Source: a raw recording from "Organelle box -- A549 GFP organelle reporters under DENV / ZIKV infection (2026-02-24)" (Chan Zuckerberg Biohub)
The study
Live A549 human lung adenocarcinoma cells, each well carrying one GFP-tagged organelle marker, are imaged under four conditions: two uninfected replicate wells, dengue virus and Zika virus. The collection allows organelles and cell shape to be compared across conditions over time.

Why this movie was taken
It is one of 17 uninfected control fields with this marker (wells A2 and B2); this one is from well B2. It was not chosen for what it shows and may be uneventful. Left panel: GFP-tagged TOMM70, marking the mitochondrial outer membrane, as a maximum projection that may not span the cells' whole depth, reduced in size and shown with gamma 0.7 and fixed contrast; the brightest parts can saturate. Right panel: label-free phase of the same field, one plane, reconstructed from brightfield. Spinning-disk confocal; 0.352 µm per pixel. There are only 4 frames, at 0, 6, 12 and 18 h after the first, so cells can move, divide or detach unseen between them. Bleaching, drift and focus are not corrected. Virus-stained or nuclear channels are not shown. Fields of one well may overlap.

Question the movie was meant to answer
Without virus, what do the mitochondria and the cells look like over 18 h, and what, if anything, changes, as a baseline for the infected wells?

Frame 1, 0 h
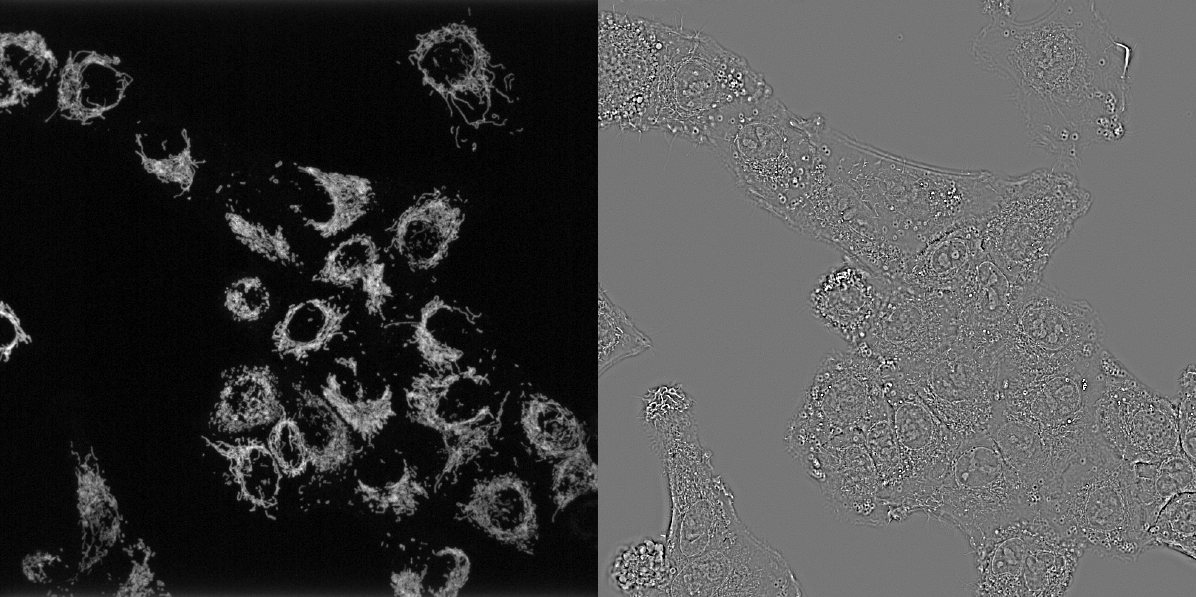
These A549 cells, an epithelial line from a lung adenocarcinoma, are growing without virus as a spread island with a few neighbours around it. TOMM70 is an outer-membrane receptor that helps bring proteins made in the cytosol into mitochondria, so its GFP tag outlines the organelles but does not report their membrane potential or ATP output. In other cells, fusion and fission continually remodel mitochondria while microtubule motors position them. TOMM70 also works with MAVS in antiviral signalling [PMC7583919], and flaviviruses are reported to alter mitochondrial shape, for example Zika virus fragmenting them in neural cells [PMC7785723], so the infected wells need this baseline of network form, position and cell health over 18 h.

At the start, most cells keep dense, largely tubular networks close to the nucleus. Some networks encircle it and others gather into a cap on one side, probably around the microtubule-organising centre. Only scattered short mitochondria and a few long tubules reach the periphery, although the phase image shows cytoplasm spreading well beyond them. The isolated cell near the top edge extends longer separate tubules, while one island cell has shorter, more fragment-like mitochondria, so form already varies without infection. A rounded, granular cell at the island's edge holds its mitochondria in a compact, clumpy ring around a nucleus whose outline can be partly traced, so it is probably not in mitosis; a second sits beside the elongated cell outside the island. Either could be stressed, dying, detaching or simply poorly spread, and one frame cannot decide.

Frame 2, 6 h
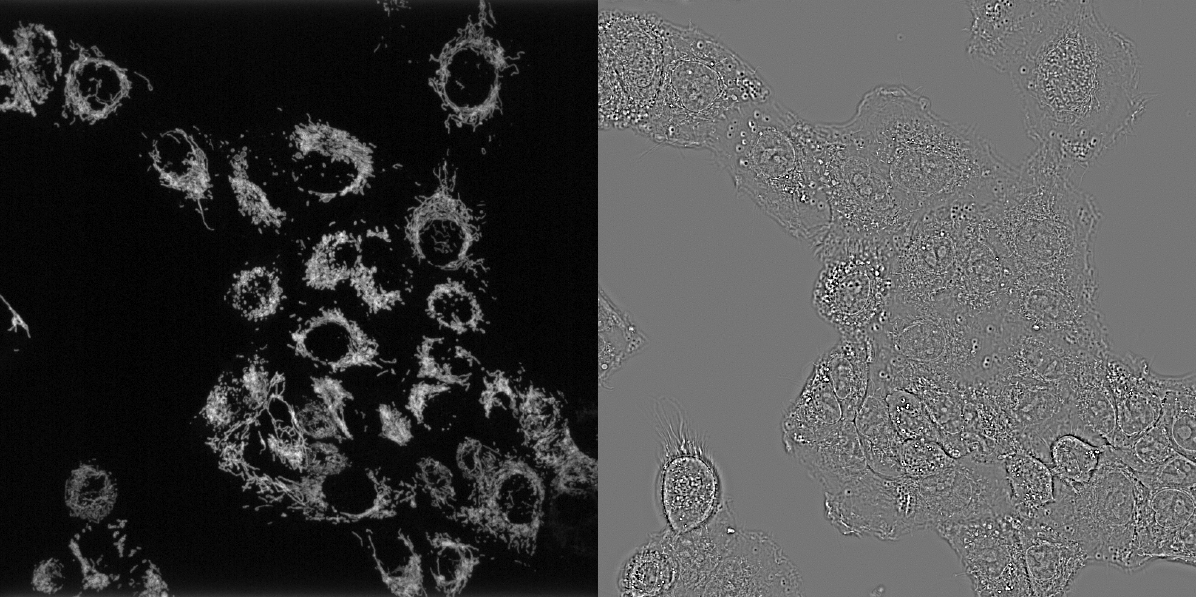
Over these six hours the uninfected cells have been dividing as well as moving: roughly 30 cells in view have become about 40. At the island's lower right, two small rounded cells lie side by side, joined only at a narrow neck, as daughters do late in cytokinesis; each already has its own loose network of tubules. Nearby, one cell with a faint TOMM70 signal has given way to two small, equally faint cells sharing a sharp border, and the island cell with short mitochondria to two smaller ones, both with short mitochondria. These are probably further daughter pairs, and they suggest that label level and network form can be passed on at division.

The elongated cell outside the island has rounded up, leaving fine retraction fibres on the substrate, with its mitochondria drawn into a compact sphere of tubules and no nuclear outline in phase. This suits mitosis, though without labelled chromosomes detachment remains possible. The granular edge cell is still attached, with a clear nucleus and a ring of short mitochondria.

At the island's upper edge a cell pushed out a broad lobe where the margin had been nearly straight, and its mitochondrial cap now arcs further around the nucleus, so the network is repositioned as the cell moves. Long tubules extend further at lower left. Neighbours thus differ in fusion–fission balance, and short mitochondria alone would not indicate infection.

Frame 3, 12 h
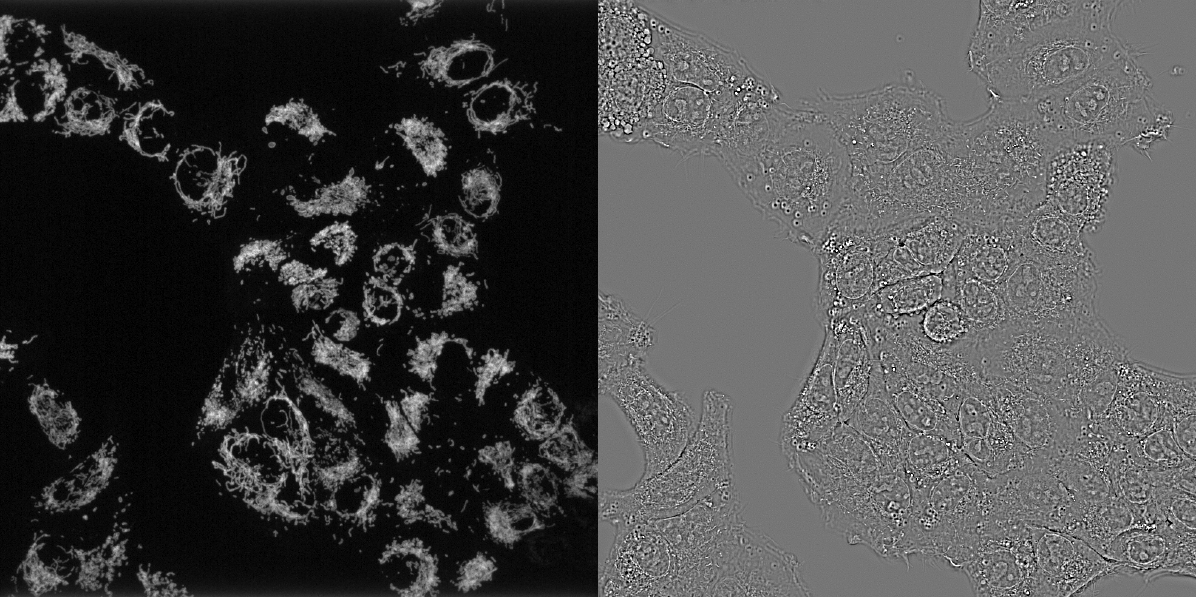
The uninfected cells keep dividing and spreading, and the sheet now holds close to 50 cells and covers about 72% of the field, against 59% at the start. Where one rounded cell sat outside the island, two flattened neighbours now share a border, each with its own elongated network; the other cells around that site can still be accounted for, which strengthens the mitotic reading at 6 h over detachment, though this cell's cytokinesis fell between frames. Near the top edge, one large cell has likewise given way to two adjacent cells, each with a nucleus ringed by tubules, and in the strand leading off the island a third new pair meets along a sharp border. The neck-joined pair has flattened into the sheet. In other mammalian cells, Drp1-driven fission fragments mitochondria for partition in mitosis, and fusion restores them afterwards [PMC10378656]; here the rounded cell at 6 h still had tubules, so full fragmentation was not seen.

The island's centre now holds more, smaller and closer-packed cells, including a touching pair with similar ringed networks. Division probably contributes, but migration could too. A small rounded cell among them holds a compact mitochondrial crescent; its fate is unclear, and the granular edge cell can no longer be followed with confidence. On the opposite edge of the island a different cell has become compact and packed with vesicles, with its mitochondria in a tight tubular ring. Networks stay perinuclear and variable, so growing density belongs in the baseline.

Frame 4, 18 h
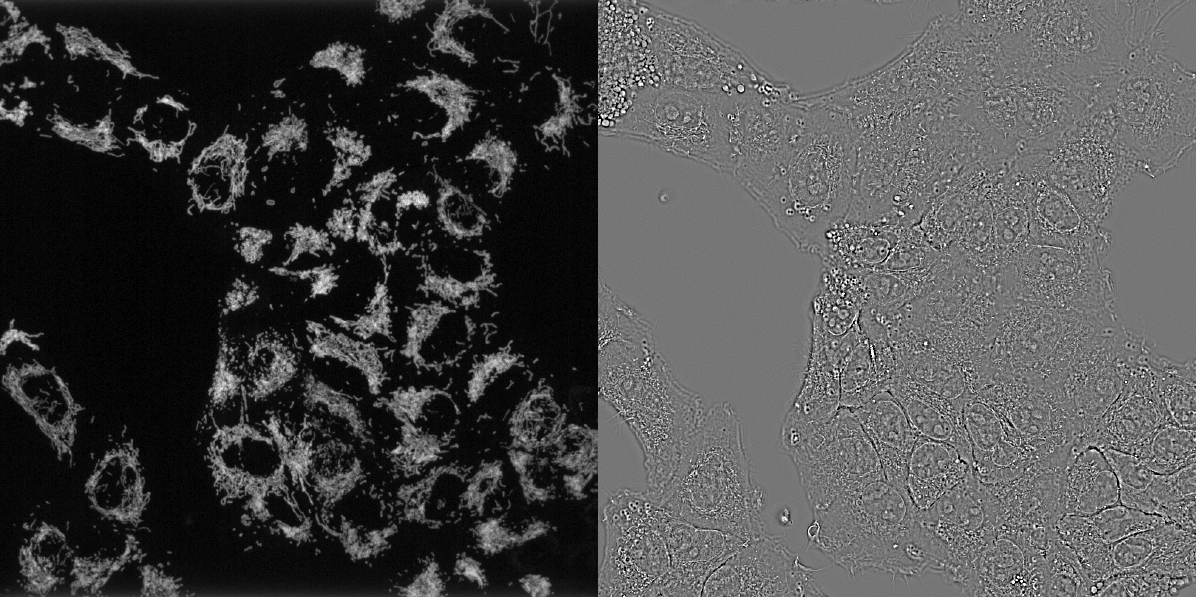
The uninfected cells keep spreading and rearranging as a sheet that now covers about 80% of the field, and their mitochondria are repositioned with them rather than changing form in one direction. At the island's top, cells have closed the notch separating them from the upper-right neighbours, leaving a smooth concave margin, as expected where cells pull together through shared junctions. In the centre, the closely touching ringed pair is no longer recognisable; many networks there now sit as caps or open crescents beside broader nuclear spaces, probably as cells flattened and repolarised. No rounded cell remains there, so the small one has probably respread, though it could have been lost unseen. Where the compact, vesicle-packed cell stood at the island's far edge, a flatter cell now carries an open mitochondrial cap, so that state may also be temporary.

Two cells at the left margin are granular and vesicle-rich, with short, clumped mitochondria. Granular cells have occupied this margin since 0 h, so this is probably a continuing local state rather than new damage. One cell nearer the centre has an unusually bright, tight knot of short mitochondria, while lower-left neighbours retain tubules. Without virus, then, the baseline over 18 h is movement, division and persistent cell-to-cell variety, including fragmentation in a few cells. The mitochondrial signal per area of cell stays nearly constant while cells rise from about 30 to just over 50, with no field-wide fragmentation, network collapse or net cell loss.

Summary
A549 cells place their mitochondria around the nucleus, probably by motors on microtubules, and adjust tubule length through fusion and fission. TOMM70-GFP shows the resulting outer-membrane form, not respiratory activity. At 0 h the uninfected island held mostly tubular rings and caps, with scattered mitochondria in the thin periphery. By 6 h cells were dividing: two small rounded cells were joined at a narrow neck, as in late cytokinesis, other likely daughter pairs had appeared, and a cell outside the island had rounded on retraction fibres with its mitochondria in a compact, still tubular sphere. By 12 h two flattened neighbours lay at that site, each with an elongated network, and similar pairs had replaced one large cell near the top edge and one in the strand leading off the island. By 18 h the sheet had joined its upper-right neighbours, and many networks were caps or crescents. Over 18 h, about 30 cells became just over 50 and cover rose from about 59% to 80% of the field. Division probably drove the crowding, with migration into the field possibly adding to it.

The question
This movie answers the question partly. All four frames show the same baseline: mostly perinuclear networks, sparse peripheral mitochondria, and tubular and short forms side by side. Comparing 0 with 18 h shows more cells and tighter contacts, but no field-wide fragmentation, collapse or net loss; mitochondrial signal per area of cell stayed nearly constant. Three other uninfected fields, from both wells, also filled in, so rising density belongs in the control. Rounding at 6 h followed by paired cells at 12 h shows that compaction can be temporary without virus. Granular cells with clumped mitochondria at the island's margin, present from the start, show that local abnormal-looking forms also occur. Six-hour gaps hide fusion, fission, most divisions and individual fates, and the projection may miss part of each network. One field cannot give the range across wells or say how infected cells differ.

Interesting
1. Cytoplasm at the upper-left edge, probably of more than one cell, was granular at 0 h and held larger, conspicuous vesicles by 12–18 h. These could be lipid droplets, lamellar-body-like compartments (A549 cells form lipid droplets, and multilamellar bodies after weeks in culture [PMC5085087]) or stress vacuoles. I am fairly sure of the vesicles, not of their identity; neutral-lipid, LAMP1 and ABCA3 labelling would separate these.

2. A rounded, granular cell near the bottom-left corner at 0 h was still rounded at 6 h, with a nucleus, but a spread cell with an extended network occupied that place at 12 h. A vesicle-packed cell at the island's right edge at 12 h was likewise replaced by a flatter one at 18 h. Rounding and granularity may therefore be reversible. My confidence is moderate to low, because neighbours could have replaced them; five-minute imaging with nuclear and death markers would tell.

3. Lower-left island cells kept long tubules from 0 h onward, while an adjacent cell with short mitochondria was followed at 6 h by two smaller cells that both had short ones, a form still present there at 18 h. Inherited state, cell-cycle stage or local density could set this fusion–fission balance. The contrast is clear, the descent is inferred and the cause unknown; lineage tracking with a FUCCI reporter and photoactivatable matrix GFP could test it.

